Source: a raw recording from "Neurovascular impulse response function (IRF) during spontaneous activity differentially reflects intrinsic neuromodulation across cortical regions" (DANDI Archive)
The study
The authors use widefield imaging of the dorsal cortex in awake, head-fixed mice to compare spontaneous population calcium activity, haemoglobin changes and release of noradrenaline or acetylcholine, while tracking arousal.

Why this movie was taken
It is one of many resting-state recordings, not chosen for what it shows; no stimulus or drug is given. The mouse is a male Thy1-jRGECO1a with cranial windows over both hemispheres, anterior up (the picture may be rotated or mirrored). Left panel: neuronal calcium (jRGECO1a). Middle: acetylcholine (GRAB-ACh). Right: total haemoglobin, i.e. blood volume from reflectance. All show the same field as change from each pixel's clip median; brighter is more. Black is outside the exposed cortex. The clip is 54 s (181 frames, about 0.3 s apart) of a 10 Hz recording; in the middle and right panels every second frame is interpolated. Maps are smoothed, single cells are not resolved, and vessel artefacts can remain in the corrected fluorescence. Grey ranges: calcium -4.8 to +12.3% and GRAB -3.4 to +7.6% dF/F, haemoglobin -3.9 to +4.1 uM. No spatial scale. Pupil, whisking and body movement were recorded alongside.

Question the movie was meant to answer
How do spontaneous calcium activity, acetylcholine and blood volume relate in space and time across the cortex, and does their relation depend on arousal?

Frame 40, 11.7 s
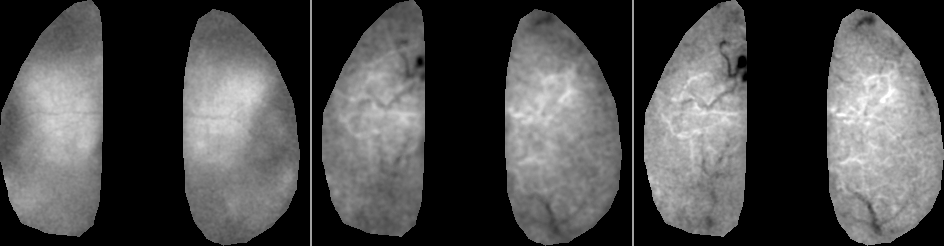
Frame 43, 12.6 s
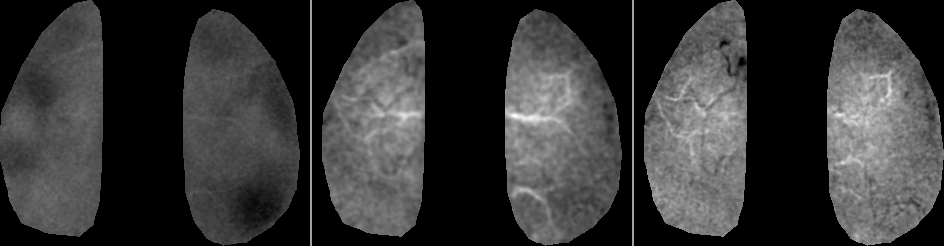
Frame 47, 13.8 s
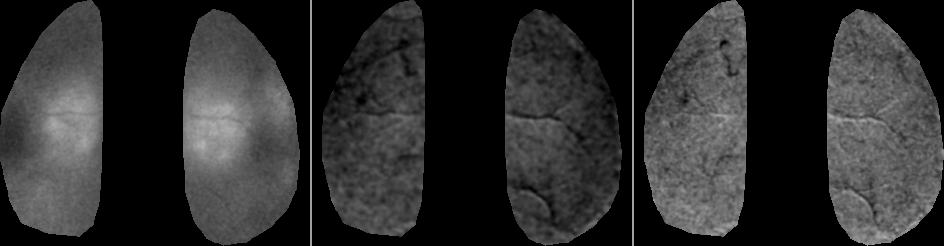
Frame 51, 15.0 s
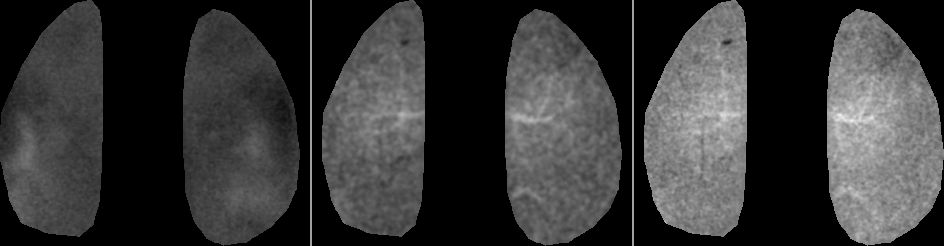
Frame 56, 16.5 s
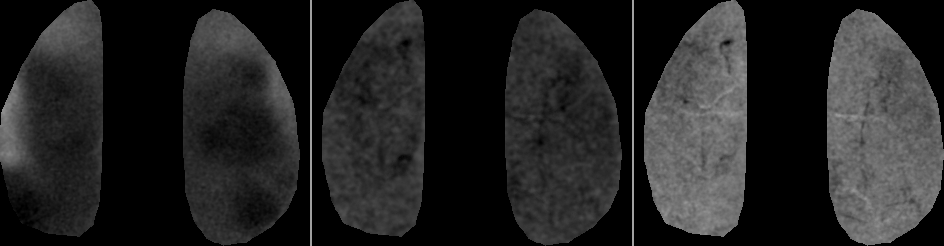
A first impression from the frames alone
Large vessels abruptly lose blood as bilateral bursts begin, before the expected filling. Seen: at 10.8 s, 19.2-19.5 s and 24.6 s the large branching vessels fall sharply in total haemoglobin while medial-central calcium rises. They largely refill within about a second, and finer branches then fill after the 10.8 and 19.5 s bursts. Established: functional hyperaemia usually takes about a second and adds blood, so it does not predict a fast loss at onset. Inference: sympathetic or noradrenergic constriction, or a venous pressure change at the start of a whisking bout, could come before local dilation. Caution: at 10.8 s the posterior window margin also brightens, and at 24.6 s the transverse vessel has paired edges, so brain displacement contributes to at least part of this.

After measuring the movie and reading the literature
Surface vessels sometimes empty as cortical bursts begin
In resting mice, 13 of 28 sudden rises in cortical activity came with a fast drop of blood in the large surface vessels (about 4 expected by chance), much like the early emptying of large veins already published for the start of walking; the cause was not tested.

The tests that would settle this (registered raw frames, 10 Hz alignment to whisks, oxy- and deoxyhaemoglobin) cannot be run on these maps. What can be shown is narrower than the first reader's wording.

When cortex becomes active, its vessels normally fill about a second later. In this resting mouse the large surface vessels sometimes do the reverse first. At 10.8, 19.2 and 24.6 s, and at 2.4 s, vessel trees over both hemispheres lose haemoglobin in one 0.6 s sample as a bilateral calcium burst starts. Vessel pixels fall by about 1.4 to 2.8 uM and the three listed events refill in 0.6 to 1.2 s. Every second haemoglobin frame is interpolated, so the order within 0.6 s is unknown.

Across five awake movies, 13 of 28 calcium steps come with a vessel loss, against about 4 by chance: main 3/4, same mouse 3/7, second mouse 4/7 and 3/6, third mouse 0/4. The count is significant only in main and one second-mouse movie. Conversely 46 of 60 losses have no calcium step. The noradrenergic-blockade movie gives 1/6, but it has another mouse, one window, a pupil near zero and no matched control.

Sideways movement does not explain the main events: most profiles are single troughs, and a shift model explains at most 0.4% although it finds a synthetic (31%) and a real (15%) shift. Against a clean loss: side asymmetry and rim brightening at 19.2 s, no net deficit in the anterior profile at 10.8 s, and in two other movies a defocus-like fit about half as good as the amplitude fit. Out-of-plane movement or window pressure remains open. Median subtraction cannot create the step; taking every sixth frame could alias breathing into it. A tissue-wide loss is not established.

The cause is untested. My best inference is a mainly venous fall in volume from a pressure or postural event in a brief arousal episode. Whisking and accelerometer bins of 2 s do not track the losses, which counts against it, though they are coarse. Noradrenergic constriction seems slow for a one-sample fall. An ongoing oscillation is not fully excluded.

The nearest paper opened is Eyre et al. 2025 (PMC11931294): an early haemoglobin fall in large draining veins at walking onset, before cortical filling, with raised intracranial pressure suggested and no neuronal recording. What is left as new is the alignment to calcium bursts at rest over both hemispheres, in two of three mice. The dataset's record does not mention it; the source article could not be found. This is a new case of a known kind.

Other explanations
(a) Apparent loss from out-of-plane motion, tilt or window pressure, about 30%. FOR: rim and paired-edge signs, regional differences, a Laplacian fit about half as good as the amplitude fit in other5 and other2. AGAINST: amplitude fits better, flanks mostly not bright. Not excluded without raw reflectance.
(b) Sympathetic or noradrenergic constriction, about 12%. FOR: the record's abstract reports NE-linked vasoconstriction; the blockade movie is null (1/6). AGAINST: a one-sample fall and 0.6 to 1.2 s refill is fast for smooth muscle (inference); that movie has another mouse, window and arousal and no matched control.
(c) Chance phase of ongoing HbT oscillation, about 10%. FOR: a negative term one sample before calcium; the count is significant in only 2 of 5 awake movies; the lagged same-frame vessel term is clear only in main and other3 (p=0.014), not other5 (0.069), other2 (0.083) or other6 (0.60). AGAINST: 13/28 against about 4.
(d) Pure x-y shift, under 5%: at most 0.4% in the four main events; up to 5% in other losses.
(e) jRGECO light leaking into the 525 nm reflectance channel, under 3%: should follow tissue calcium, not vessels (inference).

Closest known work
PMC11931294 (opened), Eyre et al. 2025: a fast early HbT fall in large midline draining veins, and in meningeal vessels, at spontaneous walking onset in awake mice, before barrel-cortex filling; magnitude independent of locomotion size; raised intracranial pressure suggested. Same: sign, speed, large vessels near the midline, refilling order, HbT imaging. Left as new: alignment to calcium bursts at rest (13/28), both hemispheres, with neuronal recording, which they say they lacked. Walking-like movement is not excluded here. They also cite kilohertz two-photon work with sharp constrictions of large pial veins.
PMC4181491 (abstract in a check, not opened): most dural vessels constrict during locomotion. PMC4764666 (related full study) could not be opened.
PMC8802326 (opened, passages): small movements raise intracranial pressure, fidgets drive haemodynamics; no burst-locked loss in the passages read.
PMC4922613 (opened, passages): global pupil-linked haemodynamic component, vessels weighted differently; no fast onset loss in the passages read.

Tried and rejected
Could not run: registration of raw frames, 10 Hz whisk/burst alignment, oxy/deoxy separation (veins not told from arteries), matched blockade control.
Even haemoglobin frames dropped as interpolated. In-plane shift rejected with synthetic and real positive controls. Body and whisking bins did not predict losses. Aligning on vessel drops gave calcium up in 0.86 of other5 drops but 0.50 in main and 0.25 in other6. A tissue-wide loss is not established: tissue correlation p=0.28 in main and 0.23 in other5, lagged tissue term p=0.43, 0.43, 0.24 in main, other5, other2, clear only in other3 (0.028); onset-aligned tissue p=0.02 to 0.035 in main, other5, other2.
PROCESSING: subtracting each pixel's median adds a constant and cannot make a step in time; small smoothing cannot either. Taking every 6th frame can alias breathing or heartbeat into single-sample swings, and HbT computed from two reflectance bands can carry movement; neither explains locking to calcium by itself, but both may add to amplitude (inference). Each clip is 54 s of 600 s, so counts are small.

